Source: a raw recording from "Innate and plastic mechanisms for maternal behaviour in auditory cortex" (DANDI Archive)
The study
Mouse pups away from the nest emit ultrasonic distress calls, and virgin females can come to retrieve them while co-housed with a mother and litter. The authors imaged calcium in excitatory or inhibitory neurons of the auditory cortex of female mice during pure tones, pup calls and tempo-morphed calls, to ask how much of the cortex's sensitivity to calls is innate and how experience and oxytocin shape it.

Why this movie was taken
It is one of many recordings from different mice, stages and sound sets, and was not chosen for what it shows. Mouse NV54 (C57BL/6), a co-housed virgin tested for retrieval every 12 hours, was imaged in vivo when she had just begun to retrieve. Pup calls with changed intervals between syllables were played; sound times are not stored. One grey panel: two-photon imaging of a calcium indicator (type not recorded) in excitatory neurons; brighter means higher calcium, which rises with firing. The clip is 59.14 s (232 frames, about 3.9 per second), raw frames 1745-1978 of 2020. A 3-frame running mean (0.8 s) and 0.6 px smoothing blur brief events; contrast is fixed, gamma 0.7. No motion or bleaching correction, so shifts of the whole picture may occur. Scale and orientation are not recorded.

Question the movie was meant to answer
Do excitatory neurons change in brightness while morphed calls are played, and if so which cells, when and how strongly?

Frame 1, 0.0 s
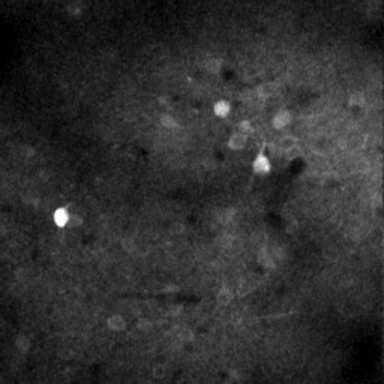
Excitatory neurons of the auditory cortex, mostly pyramidal cells, are being watched in a living virgin female who has just begun to retrieve pups. Sound reaches such cells through the thalamus and local recurrent connections, while inhibitory neurons, unlabelled here, limit when and how long they fire. Each spike opens voltage-gated calcium channels; calcium enters and binds the indicator, then pumps clear it over a fraction of a second to seconds, so a burst should appear as a quick rise and slower fall. Calls with altered syllable intervals test whether the cells are tuned to the natural tempo of pup distress calls.

At this moment most of the population looks quiet: many somata are faint rings, with indicator in the cytoplasm around a darker nucleus, barely above the neuropil of fine dendrites and axons. Dark spots and streaks are probably blood vessels, which lack indicator. Three cells stand out, one with a tapering process that is probably its apical dendrite. They may be firing, but one frame cannot separate high calcium from heavy indicator expression; the evenly filled round soma, with no dark nucleus, hints at the latter. Only changes over time will tell.

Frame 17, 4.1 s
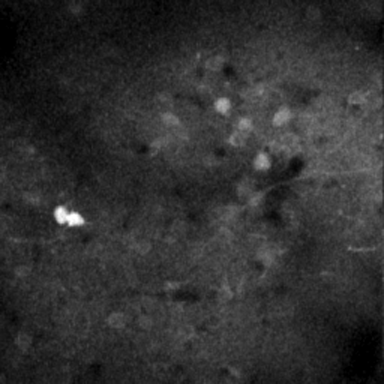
A single excitatory neuron fires a strong burst while the population around it stays mostly quiet. The faint soma touching the brightest cell is near baseline until 2.0 s, then glows intensely by 2.8 s, with a short process lit beside it, and is still bright at 4.1 s. A focus shift is unlikely, since this soma was already visible and its neighbour changed little. Spikes have probably opened calcium channels faster than pumps can clear the ion. Such sparse firing could be a response to a call or spontaneous; without sound times, the movie cannot say.

The pyramidal cell with the apical process fades over the interval, which fits calcium being cleared after earlier firing. However, its process also fades from view while other thin neurites appear elsewhere, so a small change in depth may contribute. The round, filled soma dims only slightly, still consistent with heavy indicator expression.

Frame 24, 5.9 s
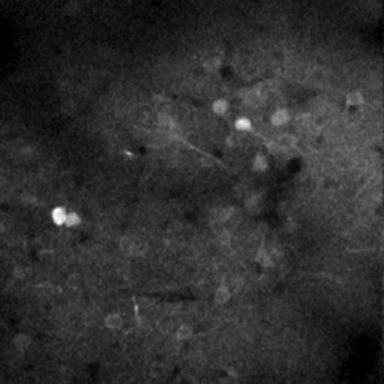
The first burst is ending as a second excitatory neuron becomes active. The soma touching the brightest cell dims from about 4.1 s and has lost roughly half its brightness by 5.9 s, while its neighbour stays bright. This suggests that firing has slowed and pumps are clearing its calcium, although it remains above its starting level. Meanwhile a soma lying between two brighter ones in the upper cluster, the round, filled cell and a larger neighbour toward the vessels, brightens steadily from about 4 s to a peak near 5.6 s, with a thin process, probably a dendrite, visible beside it. Nearby somata hold steady or dim slightly, so this cell has probably fired on its own, about two seconds after the first; a common sound or chance could explain that order.

The imaging plane also seems to have moved slightly: a vessel's outline changes and one long neurite near it disappears. Another long neurite lights up as the second soma rises, so it may carry calcium of its own rather than simply enter the plane. The growing bright spot beside a vessel may reflect depth, and depth may exaggerate both somatic changes.

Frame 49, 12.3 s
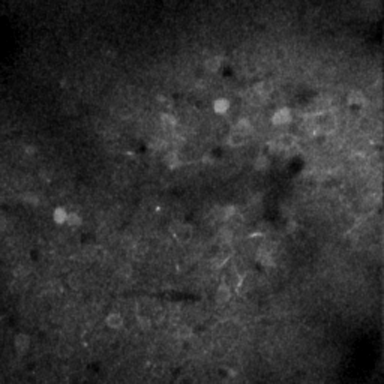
Calcium is clearing from the cells that were active earlier, while a third excitatory neuron takes its turn. The soma between the two bright upper cells falls steeply between 5.9 and 6.9 s, then more slowly to near its neighbours by about 10 s. The brightest cell and its partner fade together over about 6 s, which suggests that pumps are removing calcium with little new firing. The brightest cell therefore also held high calcium, not just a large store of indicator.

The round, filled soma in the upper cluster rises between 9.2 and 10.0 s, then slowly declines. It has probably fired, so heavy expression alone cannot explain its brightness. The long neurite seen at 5.9 s fades along with the soma that had just burst and relights briefly near 10.2 s, as the round cell rises. A neurite can brighten with its own calcium, so it is a poor guide to depth, and a small shift may contribute to its return. The many neurites and a ring-shaped soma visible by 12.3 s more likely reflect another depth shift than synchronized activity. Activity remains sparse and staggered, with no population-wide response.

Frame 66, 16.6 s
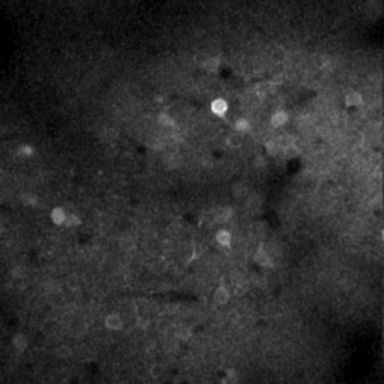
Several excitatory neurons now fire bursts in quick succession, the densest activity so far. The soma between the two bright upper cells starts rising by 13.8 s and peaks near 14.3 s, its second burst about 9 s after its first, while the brightest cell of the touching pair rises modestly again. By 15.1 s a neuron below the vessels, barely visible at 14.3 s, glows along with a short process. Both bursting somata then fade over one to two seconds, as expected when pumps clear calcium after spiking slows. By 16.6 s the round upper soma flares abruptly, and a soma near the opposite edge brightens too. Nearby somata stay steady, so a focus shift alone is unlikely.

The round cell now shows a bright rim around a dimmer centre, so the earlier hint from its even filling is weakened: its cytoplasm rose more than its nucleus, although a depth change could also expose the nucleus.

The staggered bursts could reflect cells tuned to different parts of a call sequence, shared local excitation or spontaneous firing; without sound times, these cannot be separated.

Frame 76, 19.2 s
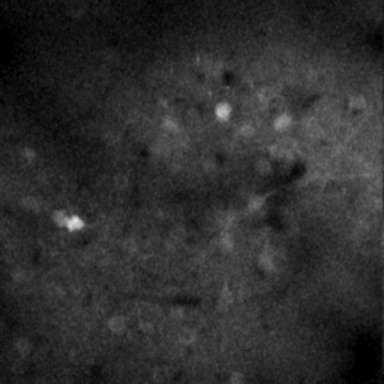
The partner neuron in the touching pair fires a second strong burst, about 15 s after its first, assuming this is the same cell. Its soma is faint at 16.6 s, clearly brighter by 17.2 s and strong from about 18.4 s, with thin processes lit on at least two sides. The rise over more than a second suggests repeated spiking that adds calcium faster than pumps remove it. The lit processes are probably dendrites invaded by back-propagating spikes, though depth may help reveal them. Its neighbour dims meanwhile, so the two cells do not fire as a unit.

The round upper cell stays bright until about 18.4 s, then drops. Its centre fills in, which could reflect calcium reaching the nucleus or a different optical slice. After 18.4 s the tissue clearly moves: ring-shaped somata blur, the vessel outline changes and a soma with a process appears beside it. The round cell's abrupt drop therefore cannot be read as calcium clearance alone. The pyramidal cell beside the vessels barely changes; it had already faded to a faint disc and stays quiet.

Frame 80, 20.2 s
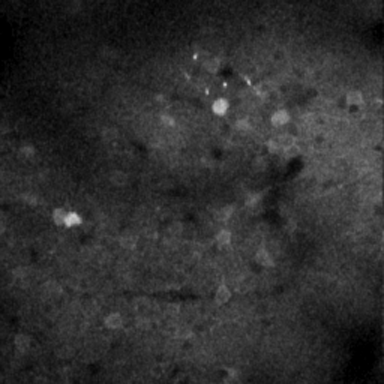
The tissue settles into a slightly different optical plane, and the most striking change is a set of small bright points and one short, thin streak around the round upper soma. They are only traces at 19.2 s, strengthen through 20.0 s and persist. They are probably dendrites crossing the plane, mostly in cross-section. Their clustering in one place suggests branches of one active neuron, perhaps the round cell or one at another depth, with spikes carrying calcium into the whole tree. But vessel edges, ring-shaped somata and the soma with a process beside the long vessel sharpen over the same second, so focus alone could reveal these branches.

The round cell stays bright and evenly filled, with no clear new rise, so the points do not accompany an obvious somatic burst there. The partner neuron remains high and dims only slightly, fitting slow calcium clearance or some continued firing. No other soma clearly bursts, so activity stays sparse.

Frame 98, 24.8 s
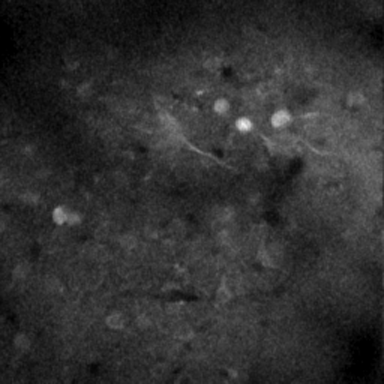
Activity passes to new processes and then to new somata. The points around the round upper soma fade by 21.0 s and are nearly gone by 21.8 s, while that soma dims slowly. An isolated ring-shaped soma, lying apart from both clusters, brightens between about 20.2 and 21.5 s, then fades with a time constant near 2 s. That quick rise and slower fall fits a small burst, although depth shifts continue. A neurite beyond the vessel lights up by 21.8 s, peaks near 22 s and fades over the next two seconds. Its neighbouring somata and the vessel look much the same, so this is probably calcium in the dendrite of an active neuron whose soma lies outside the plane.

In the touching pair, the original cell brightens by 22.5 s as its partner declines, again showing that they fire separately. The soma between the two upper cells rises at 24.1 s and is intense by 24.8 s, its third clear burst, about 10 s after the second. Its neighbour nearer the vessel brightens by about a third at the same time, with nearby processes and a long neurite elsewhere. That neurite also lit during the first burst, so it may share input with this soma. The near-coincidence could reflect shared input, perhaps a call, or chance.

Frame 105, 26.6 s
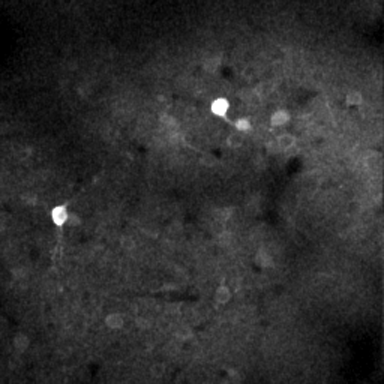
Two excitatory neurons far apart burst about half a second apart. The round upper soma begins to rise by 25.6 s and is intense from 26.1 s, its strongest burst so far. The original cell of the touching pair rises by 26.1 s and keeps climbing to 26.6 s, back to the display limit it last reached in the opening seconds, while its partner stays dim. Its rim outshines its centre, as expected if calcium and indicator are mainly cytoplasmic, and thin processes emerge from both ends of the soma. These are probably dendrites carrying back-propagating spikes.

A process also links the round cell visually to the soma between the upper cells, but contact here does not prove a synapse. That soma is fading, so it does not follow the burst. Ring-shaped somata near the vessel appear by 26.1 s and the long neurite fades, so depth shifted too, but it cannot easily explain such large, selective rises. Shared input, perhaps a call, could drive both cells; chance remains possible.

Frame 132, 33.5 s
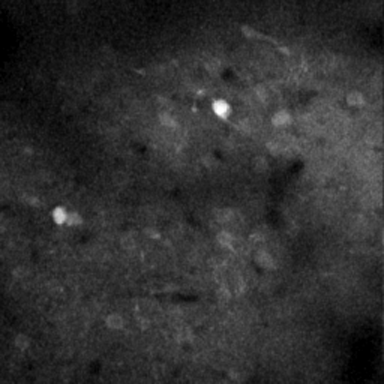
The two strongly active neurons now separate: the original cell of the touching pair recovers while the round upper cell keeps its calcium high. The pair cell is still intense at 27.6 s, its darker centre now filled, then declines mainly after 30.2 s, as expected if spiking slows and pumps catch up. The round cell dips at 28.9 s, is intense again from 30.2 to 32.3 s, and only then fades. This suggests renewed or prolonged firing, but tissue movement probably contributes to the dip because both somata blur then. The soma between the upper cells fades almost into the background, so it does not share the round cell's prolonged activity.

Thin neurites below the pair light up at 30.2 s and are mostly gone by 31.2 s; a small soma near the middle brightens around 32 s and dims. Both could be brief firing. By 33 s two bright points appear beside the round cell, at the places where a pair lit near 24 s and not where the points of 20 s lay, so they are probably branches of a different process. They fade by 33.5 s as the round soma dims. A long process also appears and the ring-shaped soma by the long vessel is lost, so a depth shift probably helps reveal these processes.

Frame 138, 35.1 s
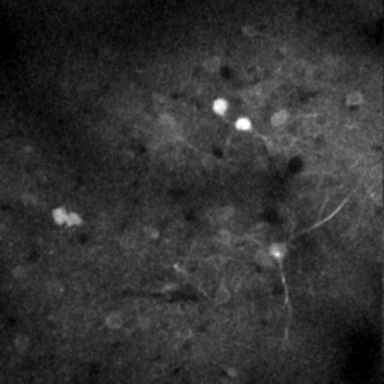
The soma between the two upper cells fires its fourth clear burst, and a many-branched neuron beside the vessels lights up almost with it. The first is nearly invisible until 34.1 s, rises at 34.3 s and is intense by 34.8 s, with a thin process, probably a dendrite, leading away. Its bursts near 5, 14, 25 and 35 s are about 10 s apart, which hints at a repeating sound or an internal rhythm, but four events cannot decide.

In the other neuron, a long process shows by 34.6 s, then soma and processes brighten together through 35.1 s. Calcium has probably spread through the tree with back-propagating spikes. The vessel outline breaks into rounder spots meanwhile, so a depth shift may sharpen these branches, but the cell stayed dim when the tissue looked much the same earlier, so firing is the better explanation.

The partner neuron of the pair rises from 33.5 s to match its fading neighbour, peaks near 34.3 s and is already falling by 35.1 s, probably a smaller burst. The neuron below the vessels that burst near 15 s also shows a small rise around 34 s. The round upper cell stays bright while its nearby points vanish.

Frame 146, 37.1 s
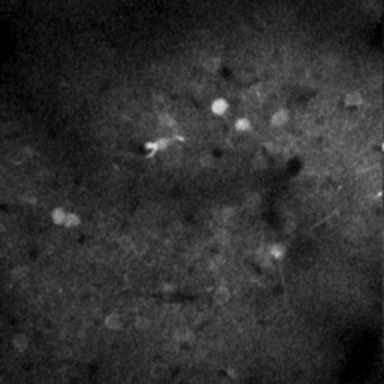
A new branched excitatory cell becomes bright while the two neurons that fired just before recover. The cell is absent at 35.1 s and faint at 35.3 s. By 35.8 s a spindle-shaped body or thick dendritic trunk shines beside a small vessel, forked at one end with a longer process at the other, and it stays bright to 37.1 s. Firing that rapidly loads soma and proximal dendrites with calcium would explain this. A thin neurite nearby vanishes in the same half-second and the long vessel's outline changes, so a depth shift may contribute, but the cell was dim when the tissue looked similar before, as near 31 s, which favours firing. The faint soma next to it changes little.

The soma between the upper cells fades steadily from 35.6 s, more than its round neighbour, which fits calcium clearance after its fourth burst. In the many-branched neuron, the dendrites fall to about a fifth of their peak by 37.1 s while the soma keeps more than half. Thin processes have more membrane per volume, a feature that speeds calcium decay in spines relative to dendrites in other work (PMC2034355). The vessels look steady over this fall, so depth is a less likely cause. The touching pair dims by about a quarter, with no new burst.

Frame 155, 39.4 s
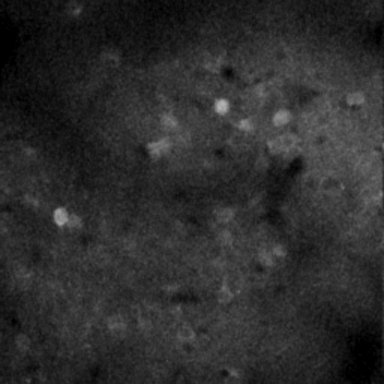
Calcium is clearing from the neurons that fired a few seconds ago, and one cell of the touching pair then fires again. The many-branched neuron's soma fades steadily from 37.1 to 38.4 s and its long dendrite is lost, while nearby somata change less, so pumps are probably outpacing any new firing. The soma between the two upper cells also keeps declining, more than its round neighbour.

The spindle-shaped cell behaves differently: it dims only slightly until about 38.4 s, then loses its fork and long process within a second, leaving a blunt, dim soma. Ring-shaped somata sharpen above the vessel and the tissue shifts sideways over the same period, so this abrupt loss is probably largely a depth change laid over slower calcium clearance.

In the touching pair, the original cell brightens between 38.9 and 39.4 s while its partner holds or dims slightly. Such a one-sided rise fits a separate burst, though the shift may exaggerate it. No population-wide response appears.

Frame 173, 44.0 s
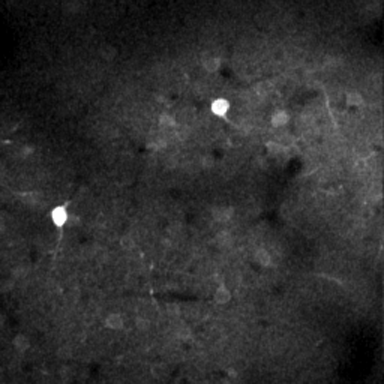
Two widely separated excitatory neurons fire strongly again within about a second of each other. The touching-pair cell that was rising at 39.4 s is intense by 40.2 s, with a bright rim and processes at both ends, probably the same cell that fired near 26 s. It stays high through 42.5 s, then climbs again by 43.3 s, so renewed spiking has probably added calcium before pumps cleared the first load; its partner stays dim. The round upper soma holds steady until 43.3 s, then flares by 44.0 s with a process lit. Near 26 s the round cell rose first, so the order is not fixed, which favours shared input, perhaps a call, over one driving the other; chance remains possible.

Scattered neurites, one beaded, appear with the pair cell's second rise and partly fade by 44.0 s. They are probably dendrites or axons carrying calcium in a wider, brief activation, although small depth shifts could help reveal them. Most somata stay near baseline.

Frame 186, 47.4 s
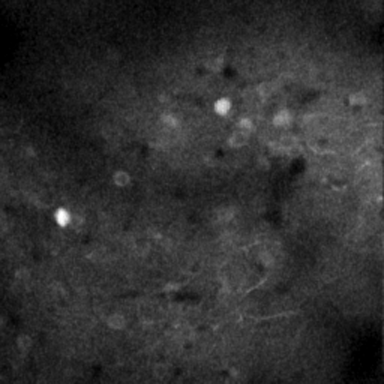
The two strongly active neurons now recover together, with no new strong burst elsewhere. The round upper cell dims gradually from about 44.5 s, and the touching-pair cell falls visibly only after 46.3 s, though its brightness may saturate the display and hide an earlier decline. Pumps are probably outpacing calcium entry in both. The pair cell's longer process is nearly gone by 45.6 s, well before its soma dims, which fits faster clearance in thin dendrites or a change of depth. Beside it, a small streak over the partner brightens at 44.5 to 45.1 s and then fades, perhaps a brief dendritic signal rather than a somatic burst.

The soma between the upper cells reappears by 45.1 s, peaks near 45.8 s and stays moderately bright. This is about 10 s after its fourth burst, so it extends the earlier spacing with a weaker fifth rise, although a ring-shaped soma emerges beside it, so depth may contribute. The isolated ring-shaped soma that brightened near 21 s reappears within half a second by 47.4 s as the tissue shifts. It stayed dim through several earlier shifts, so a new burst is probably beginning; its dark nucleus fits an indicator confined mainly to the cytoplasm, not necessarily a quiet cell.

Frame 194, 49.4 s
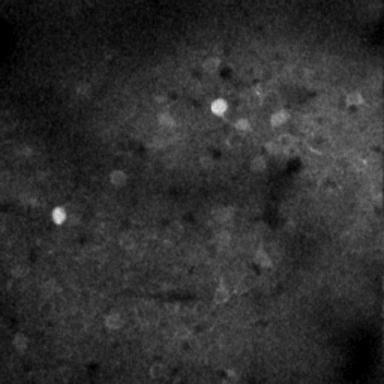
Calcium keeps clearing from the touching-pair cell, while the isolated ring-shaped soma fires briefly and recovers. The pair cell's soma dims, most clearly between 48.6 and 49.4 s, as expected if pumps now outpace calcium entry. The round upper cell dims only slightly, so its calcium is falling little; slow clearance or some continued firing could hold it there.

The isolated soma is brightest, with its centre filled, near 47.9 s, more than three times its earlier level, then decays smoothly with a time constant of about 2 s to a faint, even disc. This quick rise and exponential fall, like its smaller one near 21 s, fits a burst of spikes followed by calcium clearance. The long neurites below fade and two tapered somata, probably pyramidal cells, emerge nearby, so depth also changed, but the soma remains lit and declines smoothly across that change.

Beside the vessels, a short process and a distant bright point peak near 48.1 s and fade over the next second, perhaps a brief dendritic or axonal signal. The thin process between the round cell and the soma beside it returns by 49.2 s, without a clear burst in either cell, so depth probably reveals it.

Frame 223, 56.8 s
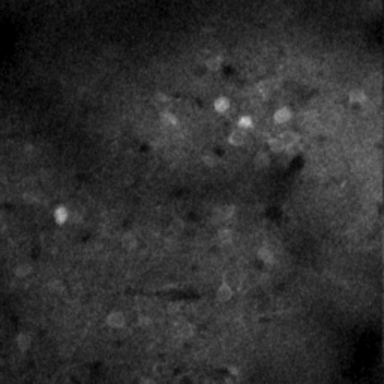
The original cell of the touching pair fires once more and then recovers, and the soma between the two upper cells bursts again. The pair cell continues dimming to about 50.9 s, is intense with a short process lit at 52.0 s, and falls steadily from about 53 s, as expected if pumps overtake calcium entry. The round upper cell fades overall instead of joining it as it did near 26 and 44 s, so their coupling, whether through shared input or chance, is not obligatory.

The soma between the upper cells is nearly lost from 50.7 to 55.6 s, then rises to a peak near 56.6 s while its neighbours change much less. With bursts near 5, 14, 25 and 35 s and the weak rise near 46 s, this strengthens a roughly 10 s spacing, perhaps from a repeating sound or an internal rhythm.

The ring-shaped soma below it brightens around 54.5 s while most structures hold steady, perhaps a small burst; it dims, then returns, and depth shifts may contribute. The isolated soma finishes its decay and disappears as its calcium clears. Short neurites near the pair's edge of the tissue light up around 53.3 s and mostly fade, perhaps brief activity.

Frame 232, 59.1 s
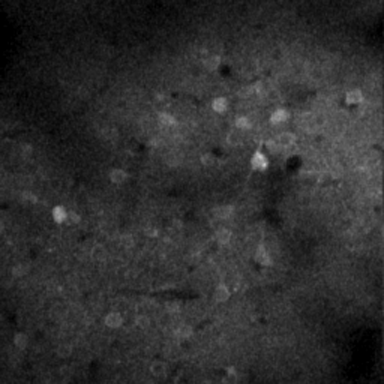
The pyramidal-shaped neuron beside the vessels becomes one of the brightest cells as the soma between the two upper cells recovers. The neuron is a faint disc at 56.8 s, strengthens from 57.6 s, is intense by 58.4 s and stays high. A short process leaves one end and a long, thin one the other, probably dendrites or an axon. A burst would load them all with calcium. The nearby vessel rounds up over the same second and a tapered soma farther along sharpens, so depth shift may contribute. But this cell stayed faint when the tissue looked much the same near 49 s, so firing is the better explanation. By its place and shape it is the pyramidal cell that was bright and fading in the opening seconds, not the many-branched neuron of 35 s, which lies farther along the vessels.

The soma between the upper cells dims mostly before the vessel changes shape, which supports calcium clearance. The pair cell and round cell fade by about a fifth.

Over the minute, firing looks sparse, staggered and cell-specific; without sound times, none of it can be assigned to calls.

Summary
Excitatory cortical neurons fire when thalamic and recurrent input outweighs inhibition; spikes admit calcium, which pumps then clear. Over this minute a few cells fired staggered bursts while most somata stayed near baseline. The touching pair's partner burst near 3, 18-20 and 34 s, while its original cell was bright at the start and again near 26, 40-44 and 52 s. The round upper cell rose near 10, 17, 26-32 and 44 s. The soma between the upper cells brightened six times, peaking near 6, 14, 25, 35, 46 (weakly) and 57 s. Others fired once or twice: a neuron below the vessels (15 s), an isolated soma (21 and 48 s), a branched and a spindle-shaped cell (35-38 s). Falls mostly took seconds, with time constants of about 2-4 s in several cells, as expected for calcium clearance.

The pyramidal cell beside the vessels is probably the same neuron at 0.0 and 59.1 s, active at both times and quiet between them. Several cells stayed dim when the tissue was in similar positions at other times, so depth alone is a less likely cause of their bursts. Depth shifts still make many neurites and faint cells uncertain.

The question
The movie answers this partly. Selected excitatory neurons do change brightness, strongly and at different times: the partner neuron at 2.0-2.8 s, the round cell at 16.6 s, the round and original pair cells at 26.1-26.6 and 43-44 s, and the soma between the upper cells at 5.6, 14.3, 24.8 and 34.8 s. Several go from faint to among the brightest cells; the soma between the upper cells rises roughly three- to fourfold in its stronger bursts, but saturation in the pair and round cells, and smoothing, prevent reliable amplitudes throughout. No population-wide response is visible. Because sound times are missing, the movie cannot show whether any burst was evoked by a call, or whether changed syllable intervals mattered.

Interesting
1. The soma between the upper cells brightens at intervals of 9.7 to 11.5 s, six times, in different tissue positions, so recurring depth shifts are an unlikely cause. A soma at the same place in another recording of this mouse with morphed calls also recurs at about 10 s on average, less regularly. A repeating sound or a slow internal rhythm could pace it. Confidence in the spacing is moderate, in a cause low. Traces aligned to sound times, plus silent recordings, would test this.

2. The distant round and original pair cells rise within about a second of each other near 26 and 44 s, but not at 52 s. They could share input or an arousal state. The tissue also jolts every few seconds, and burst onsets lie somewhat closer to these jolts than chance predicts. In other work, brief body twitches, spontaneous or sound-triggered, accompany changed activity in a subset of excitatory auditory cortical neurons (PMC13326863), so movement is a candidate; the jolts' cause was not recorded here, and the shifts they bring could bias apparent onsets. Confidence in the timing is moderate, in a shared cause low. Correlations across repeated calls and silence, with pupil and movement tracking, would separate these.

3. The touching pair often fires separately, as near 18 and 26 s. Neighbours could receive different inputs, as known from locally mixed frequency tuning in mouse auditory cortex (PMC7269667). Confidence in separate activity is fairly high, in different tuning low. Tone and call tuning measured in both cells, with overlapping signals separated, would test it.

